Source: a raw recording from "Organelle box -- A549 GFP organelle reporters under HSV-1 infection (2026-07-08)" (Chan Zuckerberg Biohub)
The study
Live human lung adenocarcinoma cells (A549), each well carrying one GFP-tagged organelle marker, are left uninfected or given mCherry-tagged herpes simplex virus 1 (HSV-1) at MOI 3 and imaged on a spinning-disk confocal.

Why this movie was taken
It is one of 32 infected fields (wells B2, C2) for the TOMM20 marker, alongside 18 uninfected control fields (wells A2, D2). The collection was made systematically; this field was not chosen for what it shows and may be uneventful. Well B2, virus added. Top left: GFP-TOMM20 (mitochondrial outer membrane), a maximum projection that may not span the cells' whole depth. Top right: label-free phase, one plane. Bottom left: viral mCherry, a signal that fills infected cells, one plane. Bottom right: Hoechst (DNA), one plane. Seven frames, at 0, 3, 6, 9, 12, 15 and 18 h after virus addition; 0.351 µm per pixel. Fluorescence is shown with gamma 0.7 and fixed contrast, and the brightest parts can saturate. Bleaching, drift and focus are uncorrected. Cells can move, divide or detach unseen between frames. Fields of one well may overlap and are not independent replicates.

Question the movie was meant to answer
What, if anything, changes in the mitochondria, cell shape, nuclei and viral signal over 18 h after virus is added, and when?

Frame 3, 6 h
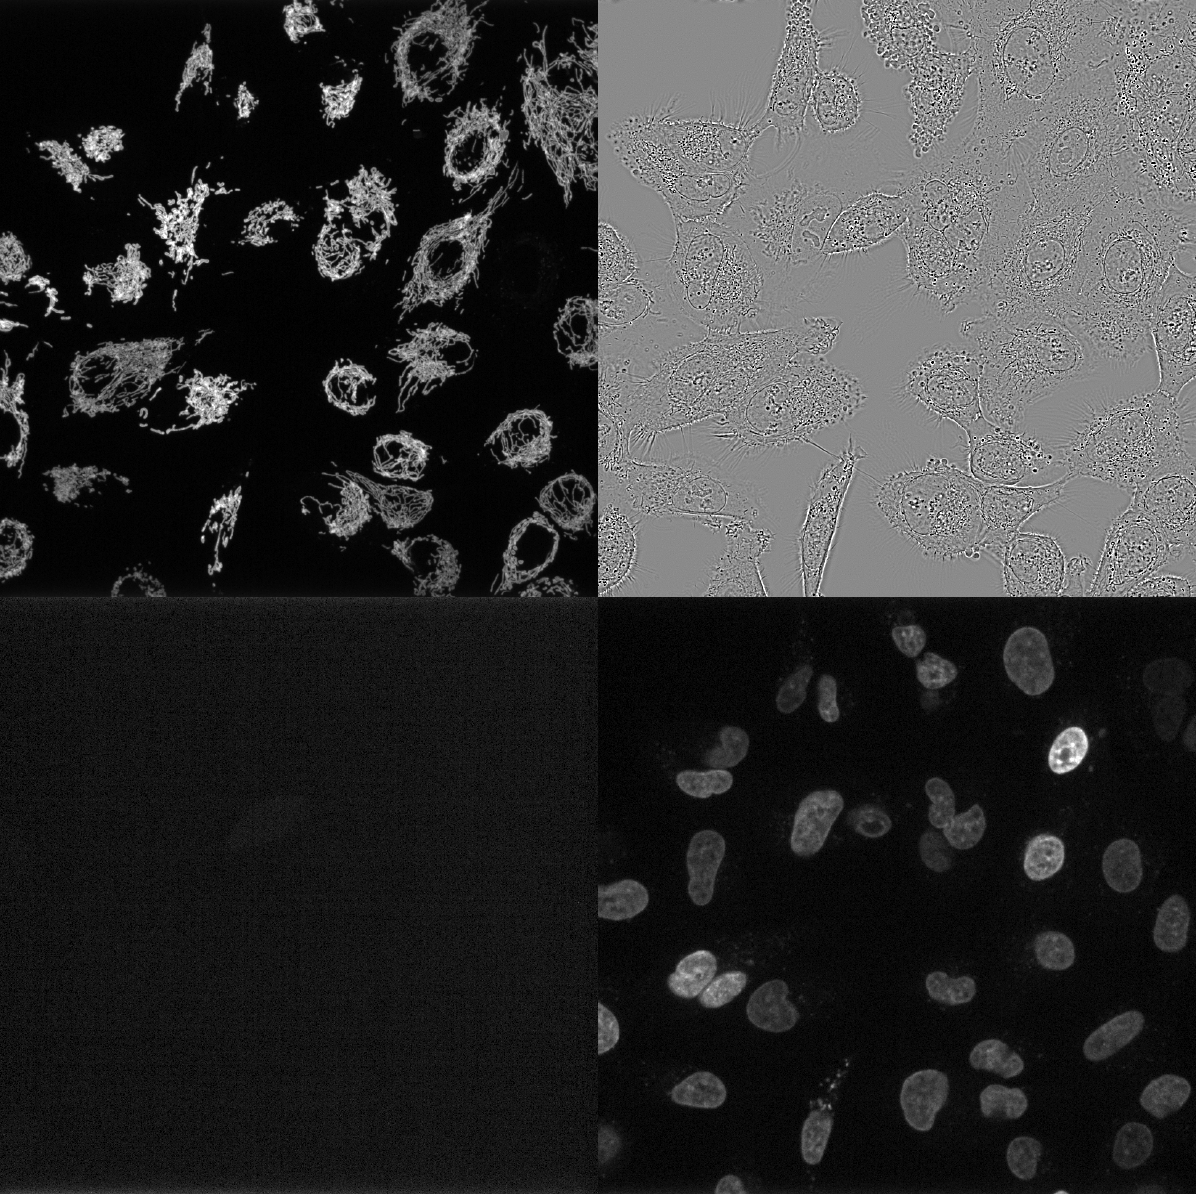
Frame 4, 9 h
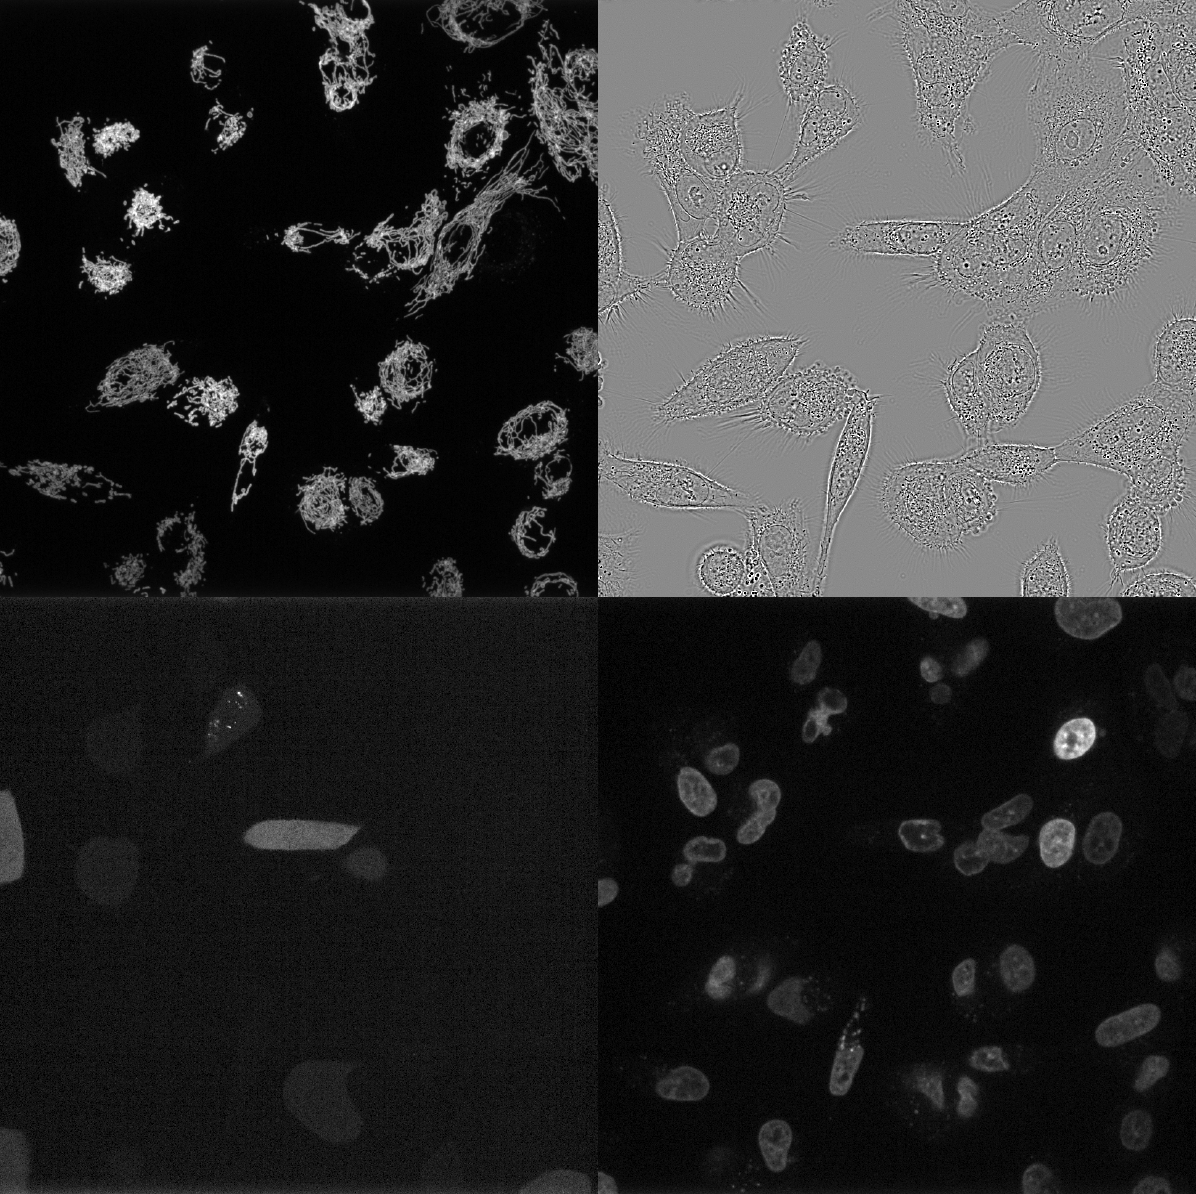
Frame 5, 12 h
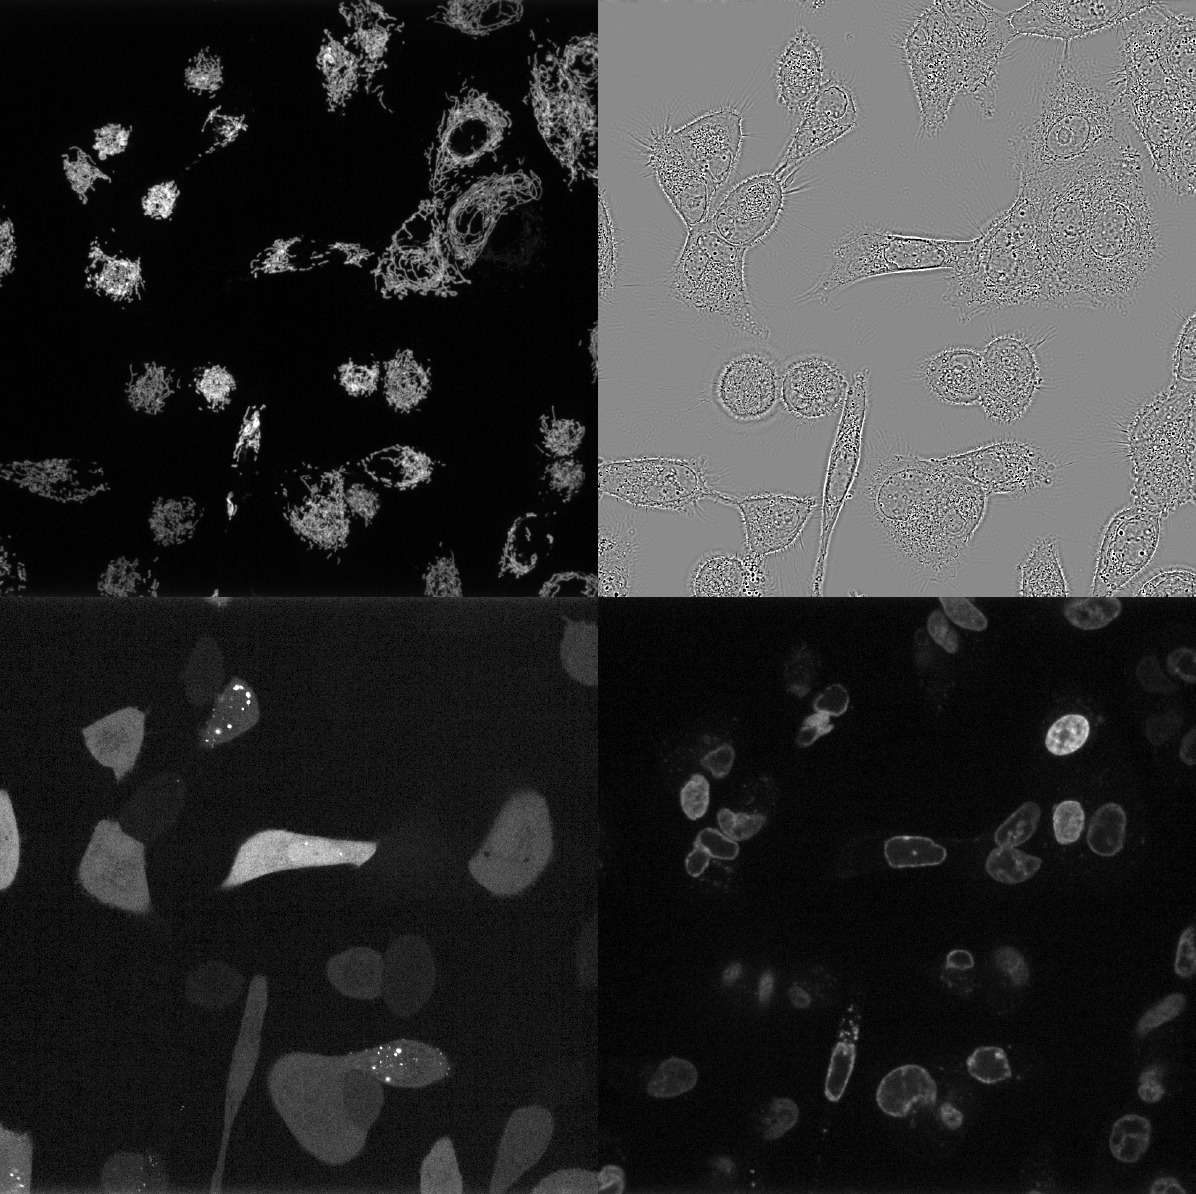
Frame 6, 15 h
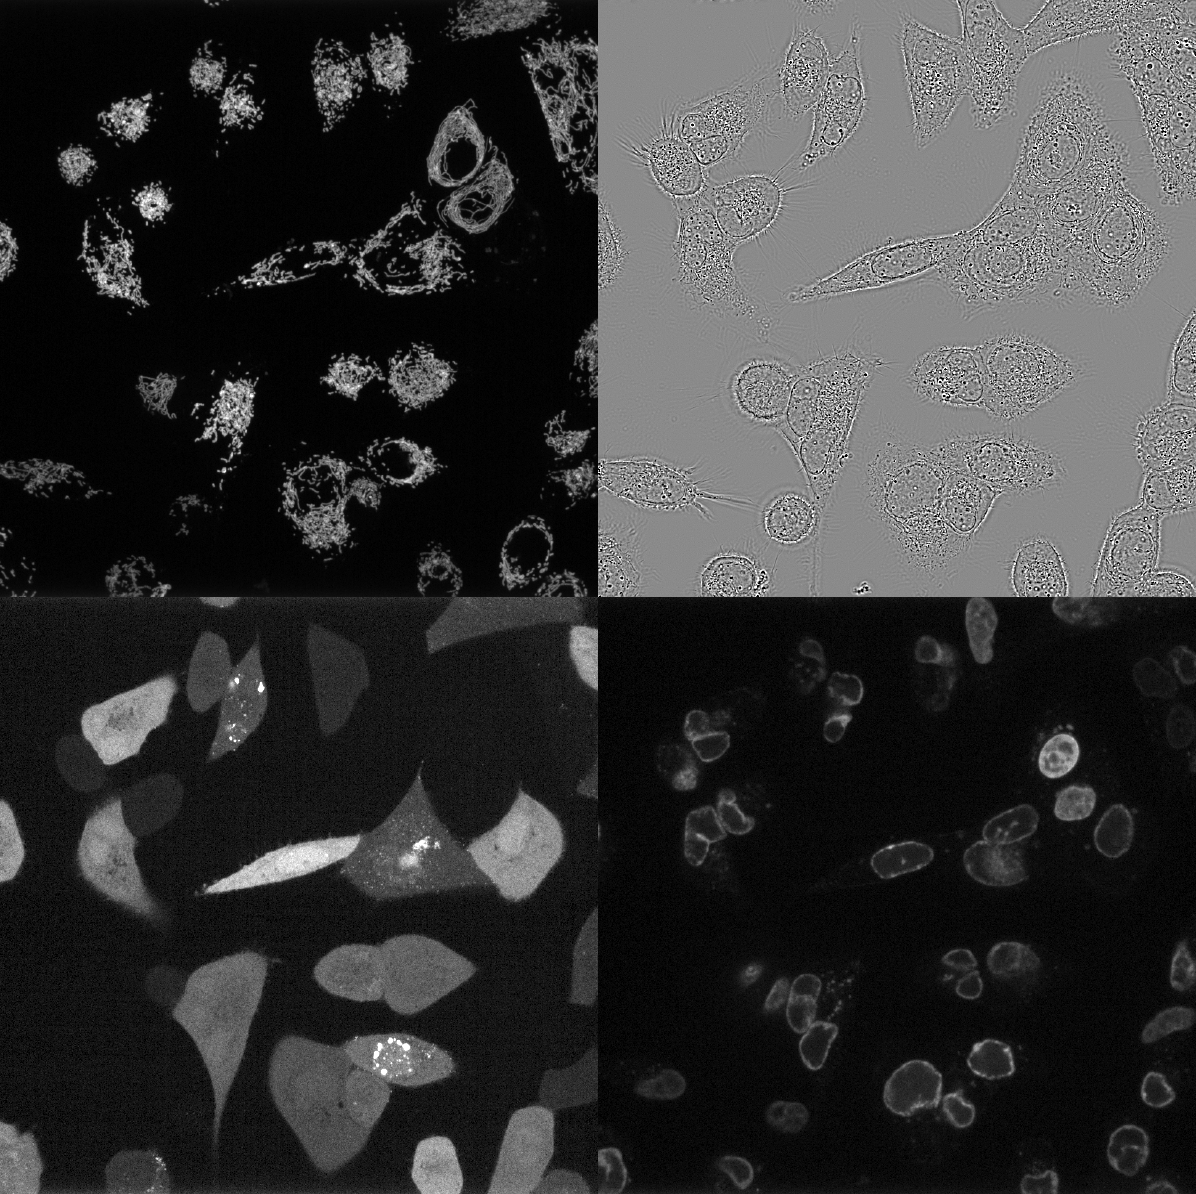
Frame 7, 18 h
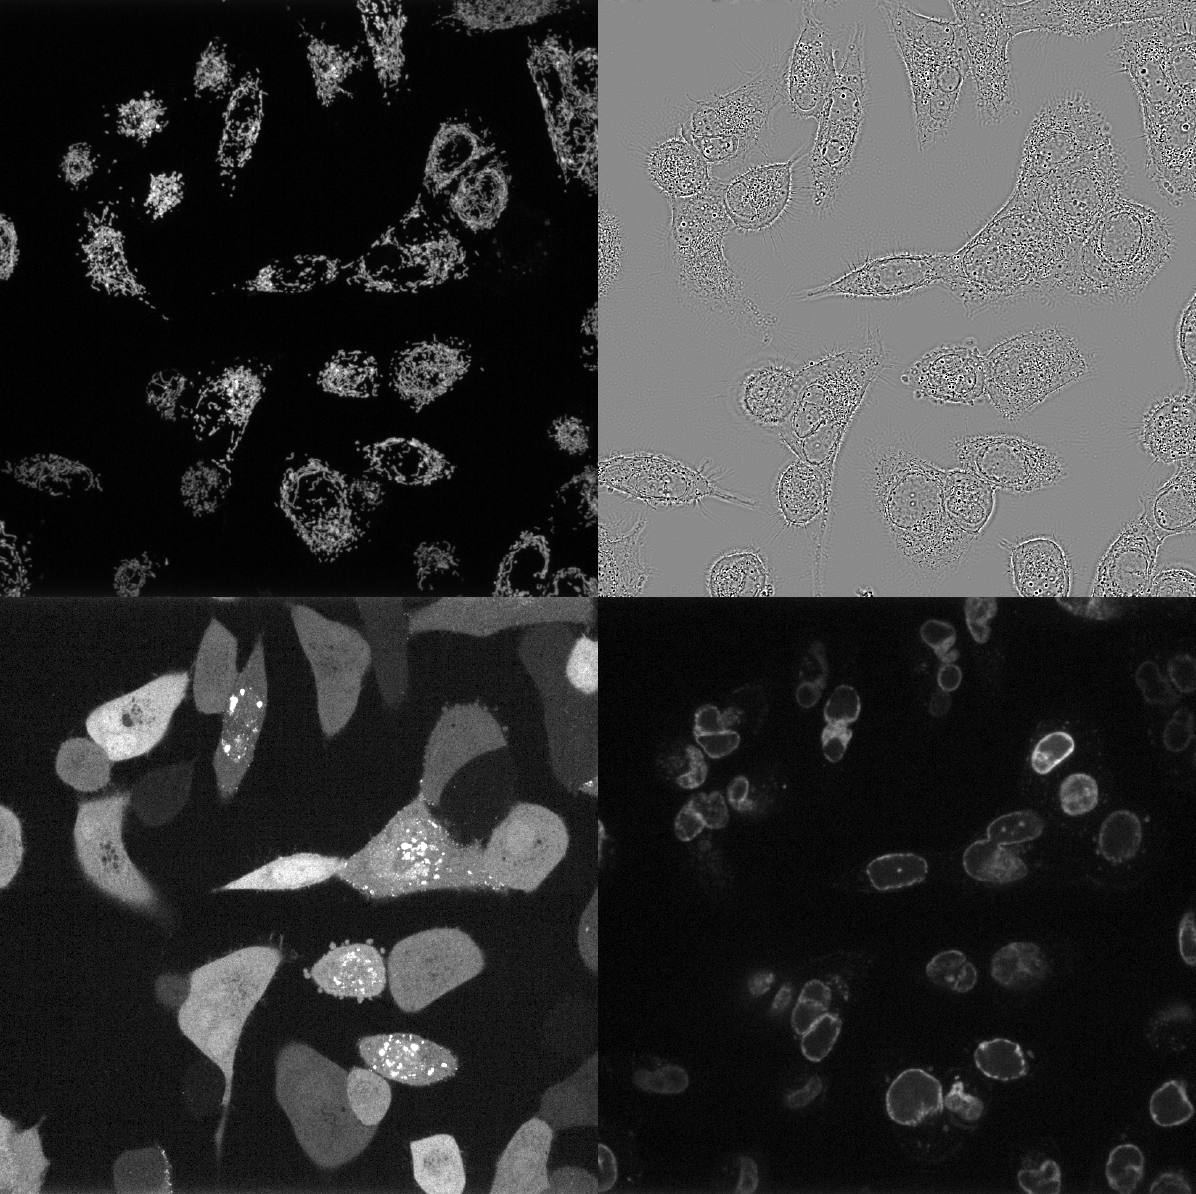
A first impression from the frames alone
Bright mCherry puncta form in a subset of infected cells and do not scale with diffuse reporter. Seen: the narrow upper cell has bright puncta at 9 h, when its diffuse mCherry is still weak. They are larger and brighter at 12 h. Other cells acquire puncta later, and the left central cell does so within one 3 h interval. The brightest diffuse cells, such as the spindle cell and the upper-left cell, have few or none. Simple overexpression aggregation therefore fits poorly. Known: mCherry resists acid and proteases, so it can persist in lysosomes. Inference: the puncta may report autophagy or lysosomal capture in some infected cells, uptake of mCherry-rich material from neighbours, or local viral assembly sites.

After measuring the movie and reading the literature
Bright viral-reporter spots in some infected cells
In about a fifth of the herpes-infected cells counted at 18 h (30 of 140), the red viral signal gathers into bright spots, and how red a cell is overall only weakly predicts whether it has them; what the spots are was not tested.

The deciding tests (which gene carries mCherry, capsid and lysosome stains, depth) could not be run, and the one location test on unselected cells was not significant. The spots are real; their cause is open.

Most infected cells turn evenly red. In 30 of 140 segmented cells at 18 h, over four infected fields in two wells, the red also gathers into four or more bright spots. All four cells named by the first reader show it. The narrow upper cell has strong spots at 9 h, when its even signal is about a fifth of the spindle cell's. The left cell of the central pair is clear at 15 h and spotted at 18 h. The spindle and upper-left cells, among the reddest, stay almost clear. All three other infected movies repeat it; neither uninfected movie, nor any frame before 9 h, has a spot.

"Do not scale with diffuse reporter" is too strong. Within fields, redder cells have somewhat more spots: rho 0.30, 0.26 and 0.20 at 12, 15 and 18 h, all significant. Planted spots show that the reddest cells are under-scored at 18 h, so the true link may be stronger. Redness is a weak predictor with clear exceptions, which does not exclude aggregation.

In eight cells chosen for clear spots, 54 of 87 large foci lie over the nucleus against 35 expected; in some, foci sit just inside the chromatin rim. But smaller spots are enriched equally, 40 of 107 large foci are outside the nucleus, and over all 25 scored cells the excess is 148 against 123 (p = 0.14). Organelles crowded around a nucleus could give such an excess in a single plane. Fine specks also lie in cytoplasm, at cell edges and outside cells in C_2_14.

The nearest paper I opened, PMC3432071, shows HSV-1 with a fluorescent capsid protein forming nuclear aggregates in a time-dependent fraction of cells. On that resemblance I put a viral structural fusion or assembly sites first, at about 35%, barely ahead of lysosomal capture (30%) and overexpression aggregates (20%). The record does not name the tagged gene; a mixed stock could explain even and spotted cells together, but is untested.

mCherry is one plane, so projection cannot have made the spots; focus shifts could affect when a spot appears. Spots saturate, so growth is measured as area. Fields of one well may overlap, and some cells recur across times.

What is left as new is modest: even and spotted cells side by side, timed to 3 h. Naming the construct and staining VP5 and LAMP1 would settle it.

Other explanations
1. Lysosomal or autophagic retention of mCherry, about 30%. For: round foci, juxtanuclear cluster in the central cell, 40 of 107 large foci outside the nucleus, perinuclear crowding, positive link with diffuse level; mCherry is known to survive in lysosomes (abstract). Against: foci on the inner side of clear chromatin rims in the lower, upper and one C_2_1 cell; bright puncta when diffuse signal is only 0.05 (upper cell, 9 h). No marker here.
2. Misfolding or overexpression aggregates, about 20%. For: area grows; pooled rho 0.20-0.30, positive in 11 of 12 field-times. Against: weak effect; spindle and upper-left cells nearly clear.
3. Uptake of red debris from neighbours, about 10%. For: extracellular specks late in C_2_14. Against: upper cell is spotted at 9 h, when few cells are red and no bright cell touches it in plane.
4. Autofluorescence, bleed-through, hot pixels or display, under 5%. Against: none in 2 of 2 controls or before 9 h; contours do not follow TOMM20 or Hoechst shapes.

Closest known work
Nearest: PMC3432071 (passages opened): HSV-1 with tagged VP26; nuclear aggregates in 25% of nuclei at 6 h and 70% at 10 h for a GFP tag, few for mRFP. Same: bright foci in a fraction of infected cells. Differs: known capsid fusion, Vero cells, no whole-cell-filling reporter; aggregates nuclear, whereas many spots here are cytoplasmic.
PMC5977239 (passages opened): HSV-2 VP26-mNeonGreen; cytoplasmic puncta, nuclear and membrane fluorescence, occasional whole rounded cells filled; earlier tagged constructs could revert to non-fluorescent. Differs: HSV-2, no aggregates.
PMC12716837 (passages opened): HSV-1 eYFP-VP26/gM-mCherry; juxtanuclear gM vesicles and extracellular particles. Differs: envelope tag, cryo-imaged U2OS.
PMC3931630 and PMC13399571 (abstracts only): mCherry released from a lysosomal fusion; mCherry through autophagosomes to nuclei. Uninfected.
Left as new: the coexistence of evenly filled and spotted cells in this dataset, with 3 h timing. No mechanism is new.

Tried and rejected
Autofluorescence and bleed-through (controls empty). Masking in bright cells as the whole explanation: it lowers recall at 18 h but not clearly at 12-15 h (62-79% against 66-84%). A first detector picked up cell edges and was replaced. My own draft claims of ten chosen cells and of spots "often" just inside the rim were corrected: eight cells, 36 of 107 foci. Nuclear enrichment did not hold over unselected cells (p = 0.14), though automatic masks miss some hollow nuclei. Panel misregistration: best mCherry-Hoechst shift 0-2 px in three fields and 3 px in C_2_14 (about 1 µm), so rim distances near 1 µm are unsafe. Projection: mCherry and Hoechst are single planes, not projections or averages, so stacking cannot create the spots, but focus change could make spots appear or vanish, including the one-interval onset; nuclear overlap may be axial blur. Reduction in size and gamma cannot explain absence in controls. Searches for a mixed-stock or reporter-heterogeneity paper gave no match.

